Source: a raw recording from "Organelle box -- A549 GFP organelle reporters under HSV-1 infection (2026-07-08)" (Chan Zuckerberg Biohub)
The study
Live A549 human lung adenocarcinoma cells, each well carrying one GFP-tagged organelle marker, were left uninfected or given mCherry-tagged herpes simplex virus 1 (HSV-1) at MOI 3 and imaged on a spinning-disk confocal.

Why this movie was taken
It is one of 21 infected fields (wells B5, C5) with this marker; 14 uninfected fields (A5, D5) are controls. The collection follows different organelles during infection; this field was not chosen for what it shows. Four panels show one field: top left, GFP-ATP1B3, a plasma membrane marker (maximum projection, which may not span the cells' whole depth); top right, label-free phase, one plane; bottom left, the virus's mCherry, which fills infected cells, one plane; bottom right, Hoechst (DNA), one plane. There are 7 frames, at 0, 3, 6, 9, 12, 15 and 18 h after virus was added; 0.351 µm per pixel. Fluorescence is shown at gamma 0.7 with fixed contrast, and the brightest parts can saturate. Bleaching, drift and focus are uncorrected. Cells can move, divide or detach unseen between frames, and fields of one well may overlap.

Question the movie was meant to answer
Do the viral mCherry signal, the ATP1B3 signal, cell shape and nuclei change over 18 h after virus is added, and if so, how and when?

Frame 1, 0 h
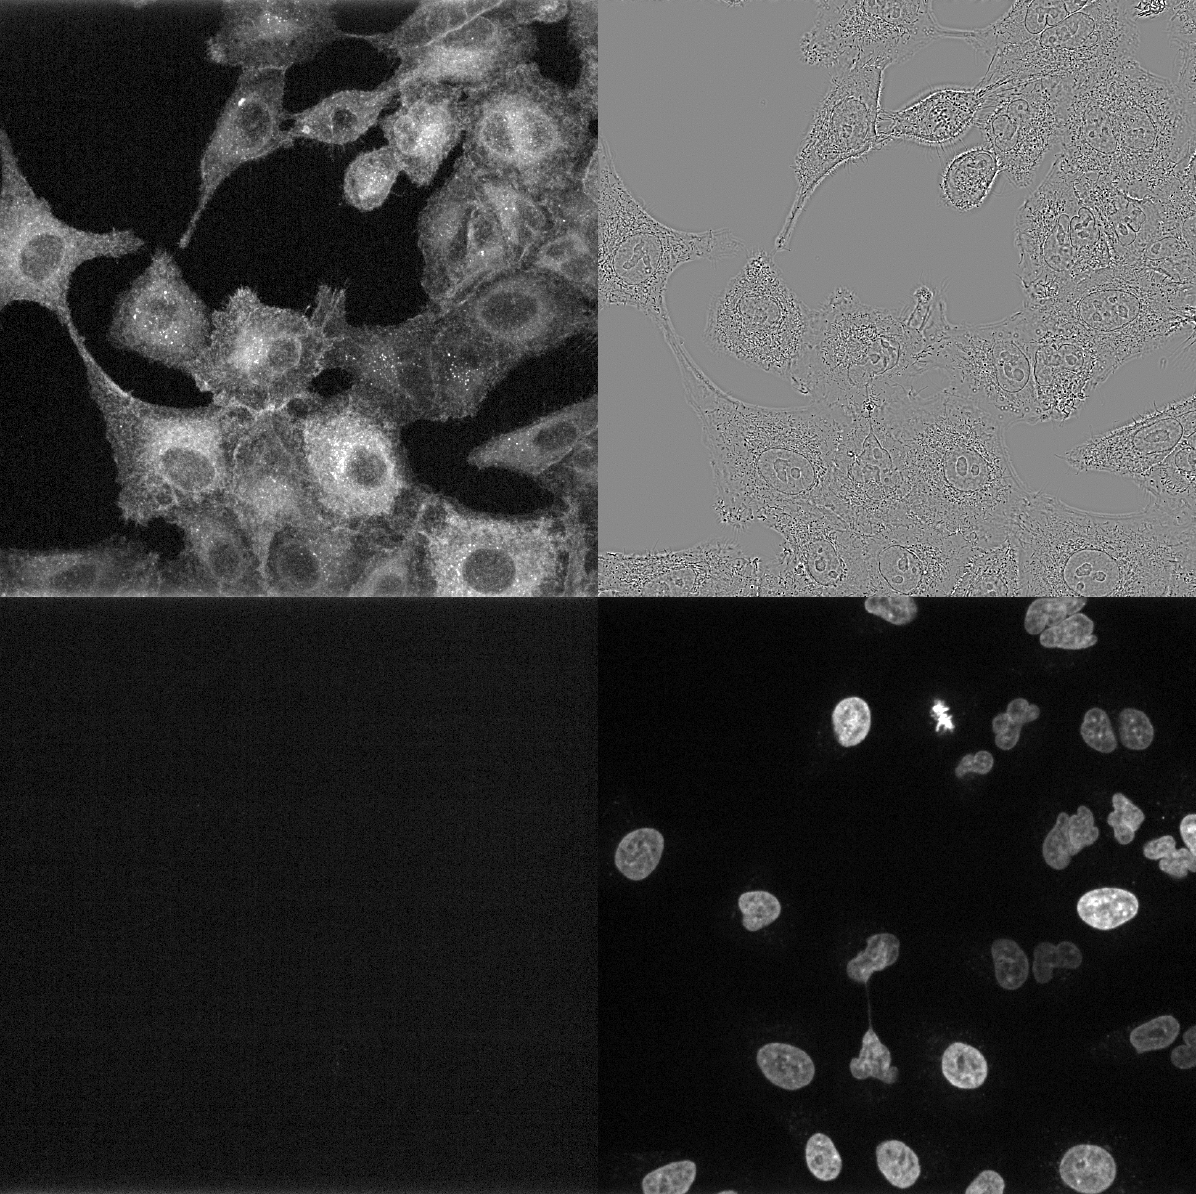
These A549 lung cancer cells are in their pre-infection state: spread, attached, and with no viral gene expression detectable, since the mCherry panel is dark. Virus has only just been added, so the darkness does not show which cells will become infected.

ATP1B3 is the β3 subunit of the Na⁺/K⁺-ATPase. It is known to pair with the catalytic α subunit in the ER and travel through the Golgi to the surface, where the pump maintains the ion gradients. Here it marks cell borders, spiky protrusions and thin tethers. It also fills a granular perinuclear zone and bright puncta, probably secretory and endosomal pools, although the projection also overlays surface membrane on the cell body. Expression varies between cells.

HSV-1 replicates in the nucleus and commandeers host synthesis and membrane traffic, so the experiment tests whether the marker, cell shape and chromatin change as mCherry appears.

Most nuclei are textured, with nucleoli clear in phase. One cell near the top is in mitosis, its chromosomes compact though its body is still elongated. A DNA thread joins two misshapen nuclei across a cell border, probably a chromatin bridge from faulty segregation. Several other nuclei are lobed. These irregularities precede any viral effect and must not be credited to HSV-1 later.

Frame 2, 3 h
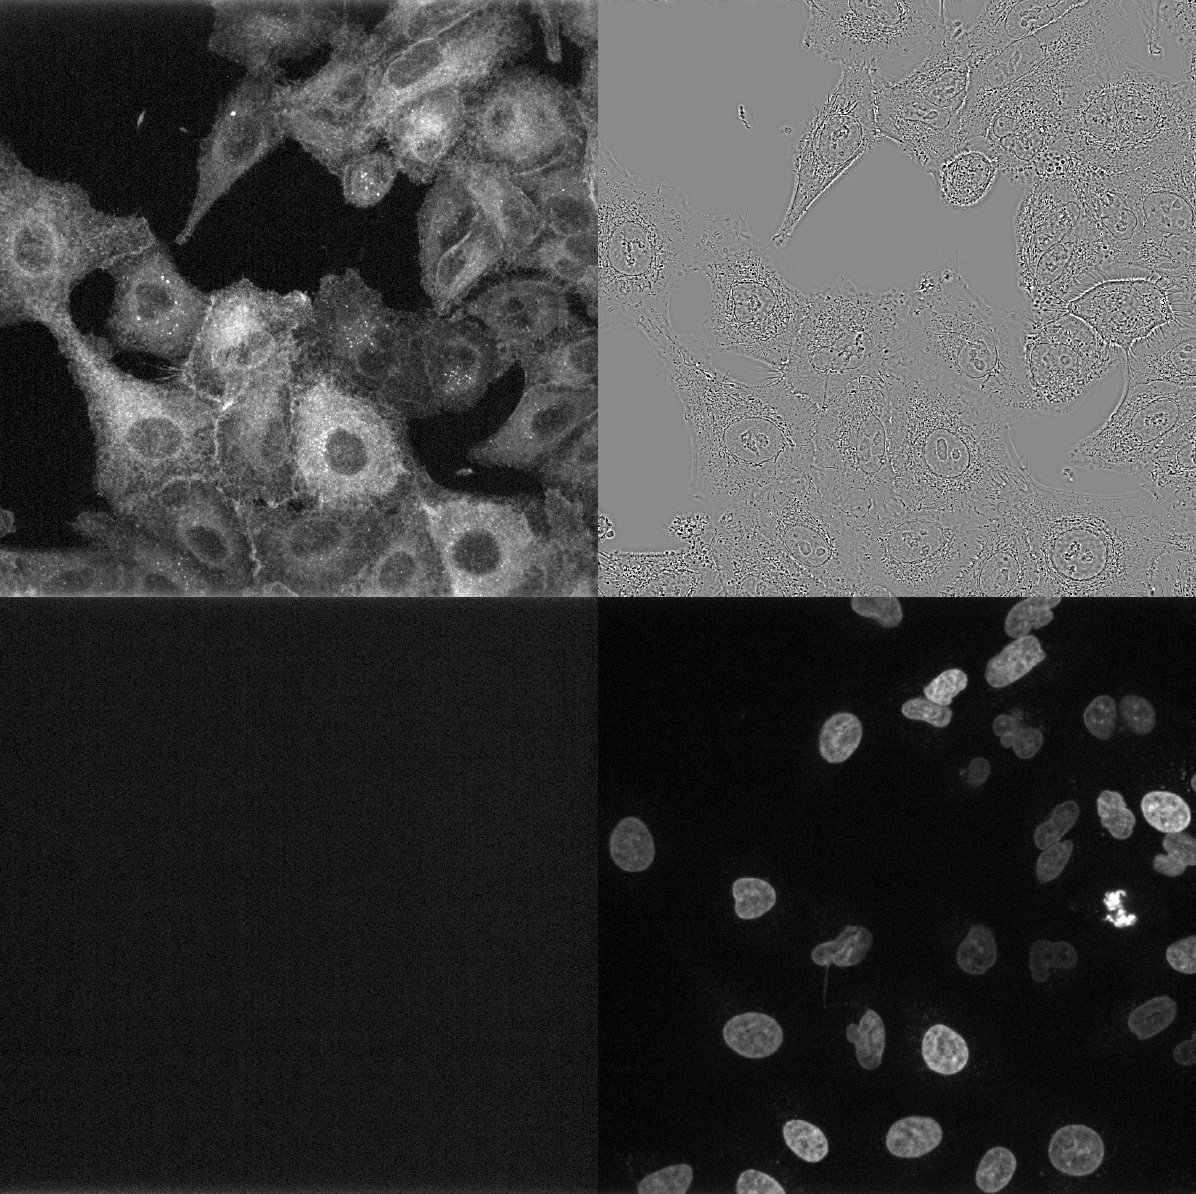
The cells are still behaving like a growing, motile population, with no mCherry detectable at 3 h. That does not rule out infection: incoming HSV-1 genomes reach the nucleus and begin immediate-early transcription within the first hours in other work, but a reporter must also be made, mature and accumulate.

The earlier mitosis apparently finished, since two closely paired interphase nuclei now occupy its place. Another cell, near the right side, has condensed its chromosomes into irregular clumps while its body has drawn in to an angular outline, so cell-cycle progression has not stopped everywhere.

Cells also migrate and spread. The far-left cell has broadened its lamella and now meets its neighbour, and ATP1B3 marks several contacts more continuously, probably because apposed membranes add their signal. Fine fibres span a narrowing gap. The chromatin thread is now sharply bent, yet a fainter strand still reaches the lower nucleus, so the bridge has survived the cells' movement. An uninfected field of the same experiment contains a similar bridge. None of this needs a viral explanation.

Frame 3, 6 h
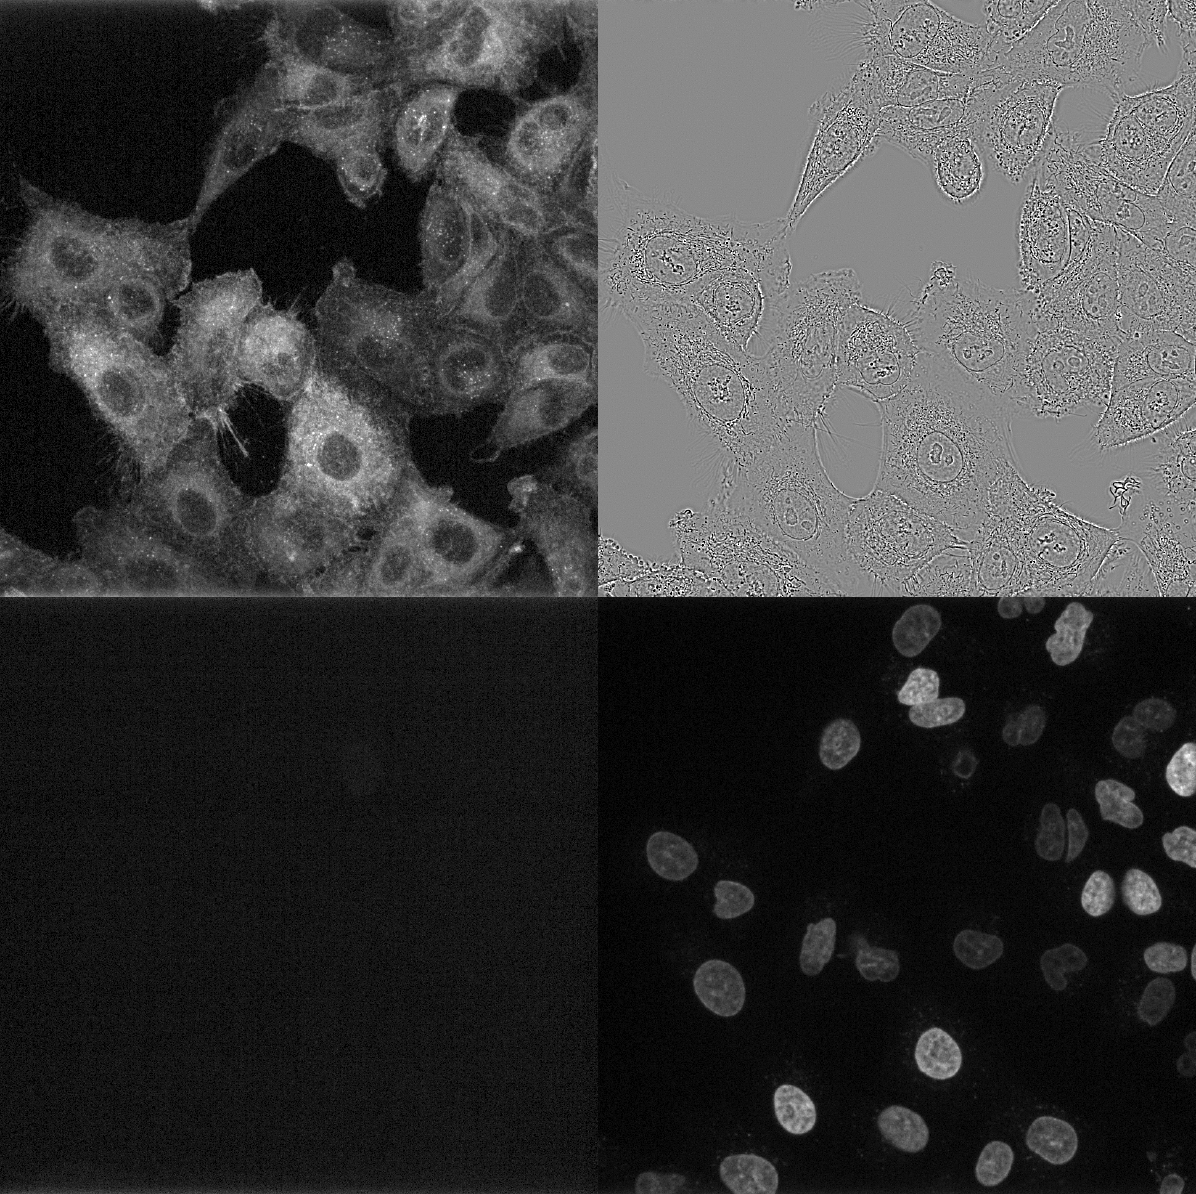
The first viral expression appears to be starting: a very faint mCherry haze coincides with the small, compact cell at the edge of the upper cluster. Its small nucleus now looks ring-like, with DNA at the rim and a dim centre. In other work, HSV-1 replication compartments push chromatin outward, but this cell was already rounded with an unusually small nucleus at 3 h, so stress could also explain its nucleus. All other cells remain dark.

The clumped mitotic chromosomes have given way to two bright, paired nuclei, so that cell has probably divided.

In the centre, cells have pulled apart and opened a gap where the lower of the two bridged nuclei lay. The continuous ATP1B3-marked contacts there are gone, and straight membrane fibres, probably retraction fibres, reach into the space. One central cell has become compact; its nucleus is probably that bridged one, now beside its partner with only a short DNA stub between them. The tapered upper cell now touches the left group. Uninfected fields are closing their gaps at this time, so early infection below reporter detection may contribute, though motility could explain one gap.

In an mCherry-dark, newly narrowed cell of the upper cluster, ATP1B3 forms short bright threads near the nucleus.

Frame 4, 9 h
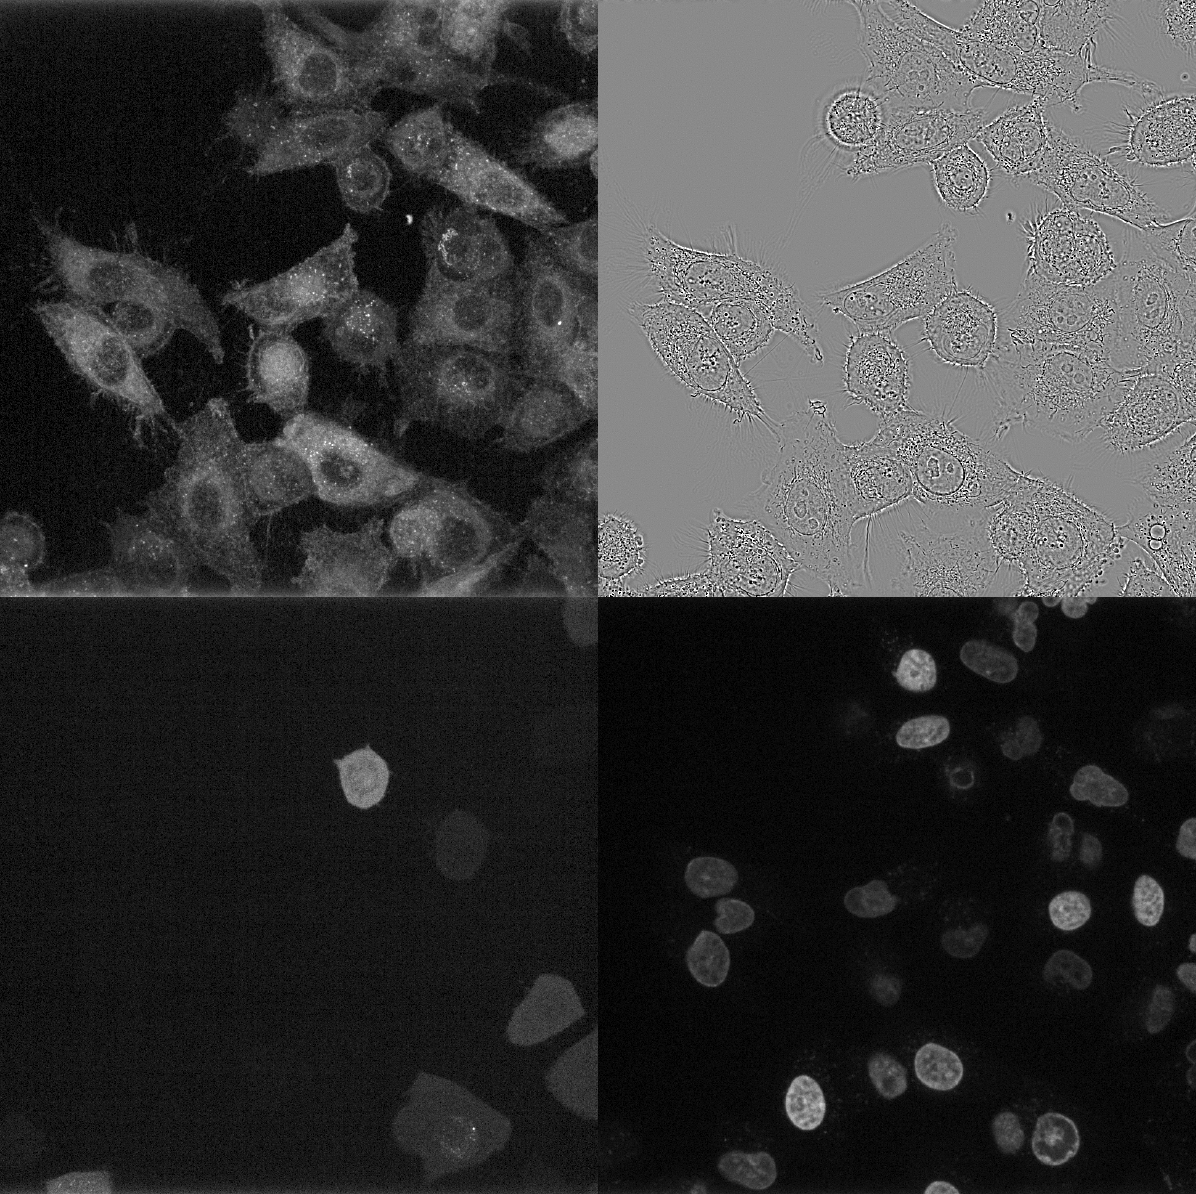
Viral gene expression is now established but out of step between cells. The small compact cell below the upper cluster fills strongly with mCherry, so its faint 6 h haze was probably real early expression. Weaker mCherry appears in several other cells, mostly toward the right and lower right. In one of these, lower right, the evenly textured nucleus now has DNA at its rim and in patches around darker spaces, with small mCherry foci inside the same nuclear outline. This fits viral replication compartments displacing chromatin, as known for HSV-1 (PMC6832731).

Cells have also retracted and rounded, opening wide gaps and leaving fine fibres, with fewer continuous ATP1B3-marked contacts. ATP1B3 gathers into bright juxtanuclear puncta and threads in the mCherry-positive rounded cell at the upper part of the right cluster. A rounding, mCherry-dark central cell also has puncta, but it carried them from 0 h, so in that cell they do not mark infection. Many retracting cells are mCherry-dark. Uninfected fields spread toward confluence over the same hours and no condensed chromosomes are visible here, so ordinary motility or mitosis explains little of the retraction; infection before detectable reporter, or signals from infected neighbours, is more likely.

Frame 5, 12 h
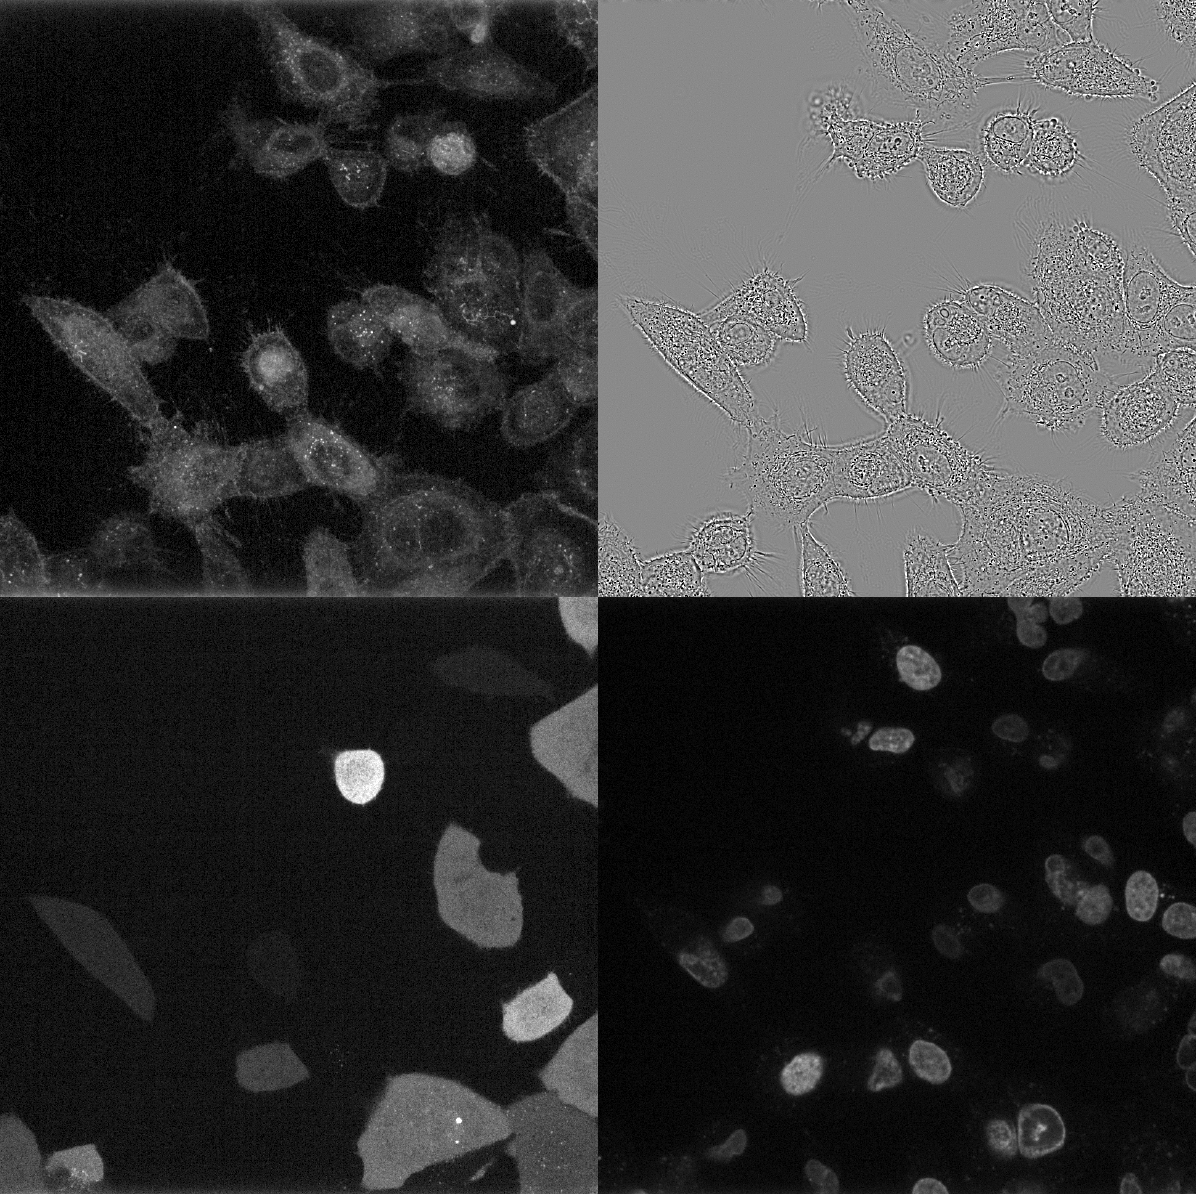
Viral gene expression is accelerating and spreading: mCherry rises sharply in cells already positive at 9 h and in the middle cell of the lower group, and becomes faintly detectable in the elongated far-left cell and the compact central cell. Staggered onset could reflect viral dose or cell state, since onset differs by more than 3 h between cells even at MOI 5 (PMC5671993), or later secondary infection.

In the large lower-right cell, DNA now forms a more continuous nuclear rim around a dark interior with a central remnant, strengthening the case for replication compartments displacing chromatin.

The positive cell that was rounded at the upper part of the right cluster now covers about 940 µm², twice its 9 h area. Its mCherry is even across two nuclei, one of which apparently lay in an mCherry-dark neighbour at 9 h. Fusion of the two cells is therefore likely, though overlap is not excluded. Its ATP1B3 includes curved threads as well as puncta, perhaps tubulated Golgi or endosomes.

An upper pair has rounded; one member has a barely detectable mCherry haze, the other is dark. Beside another upper cell, the cell that was round at 9 h is blebbing, with small DNA pieces nearby. They may be apoptotic fragments or slices through a lobed nucleus.

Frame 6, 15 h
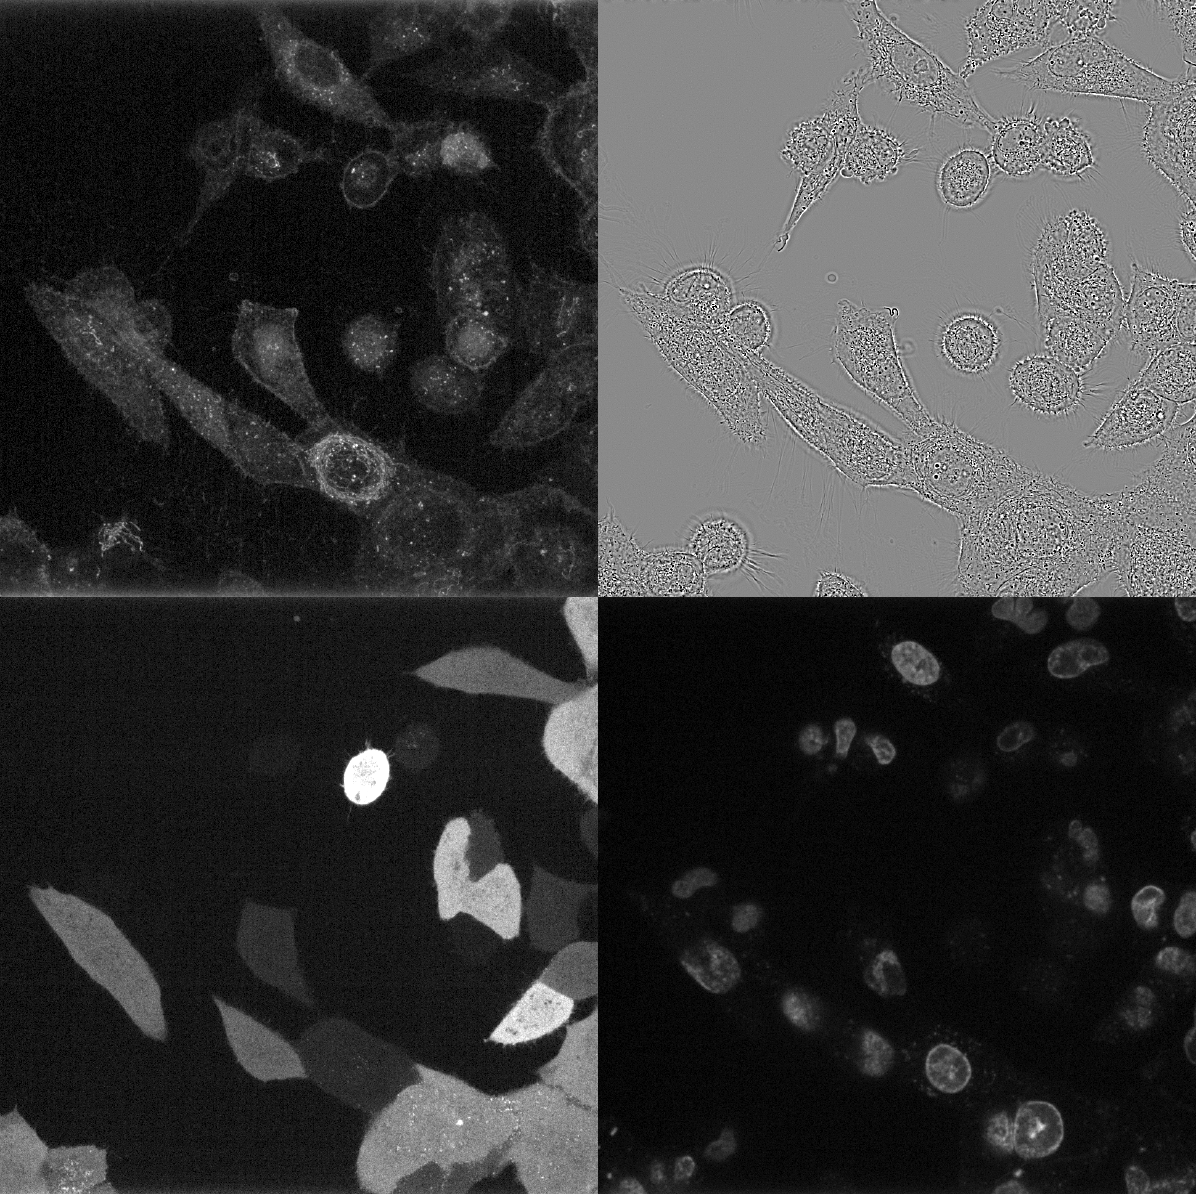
Viral gene expression continues to rise and recruit more cells, still out of step. The small cell below the upper cluster nearly saturates the mCherry display, while the far-left cell and the middle cell of the lower group brighten. One of the upper rounded pair has gone from a trace to clear signal, so its rounding and reporter onset fell in the same interval. The compact central cell is brighter and has re-spread.

The probably fused cell in the right cluster still has nearly even mCherry across both nuclei. Sharp mCherry steps between other bright and dim neighbours argue against open cytoplasmic fusion there, though the two large lower-right cells are now hard to separate by mCherry.

In a newly faint cell beside them, DNA lines the nuclear rim and ATP1B3 forms a strong granular ring around the nucleus. The cell remains spread, so rounding alone does not explain the ring; retention in ER or dispersed Golgi is plausible. The elongated mCherry-positive upper-right cell also now has DNA at its rim around dark spaces.

Shape remains an unreliable marker: the puncta-rich central cell and one at the right cluster's lower edge are round and mCherry-dark, and only one of a round left pair shows a faint haze. Intact-looking nuclei in attached cells now occupy the site of the earlier blebbing, so death there is not shown.

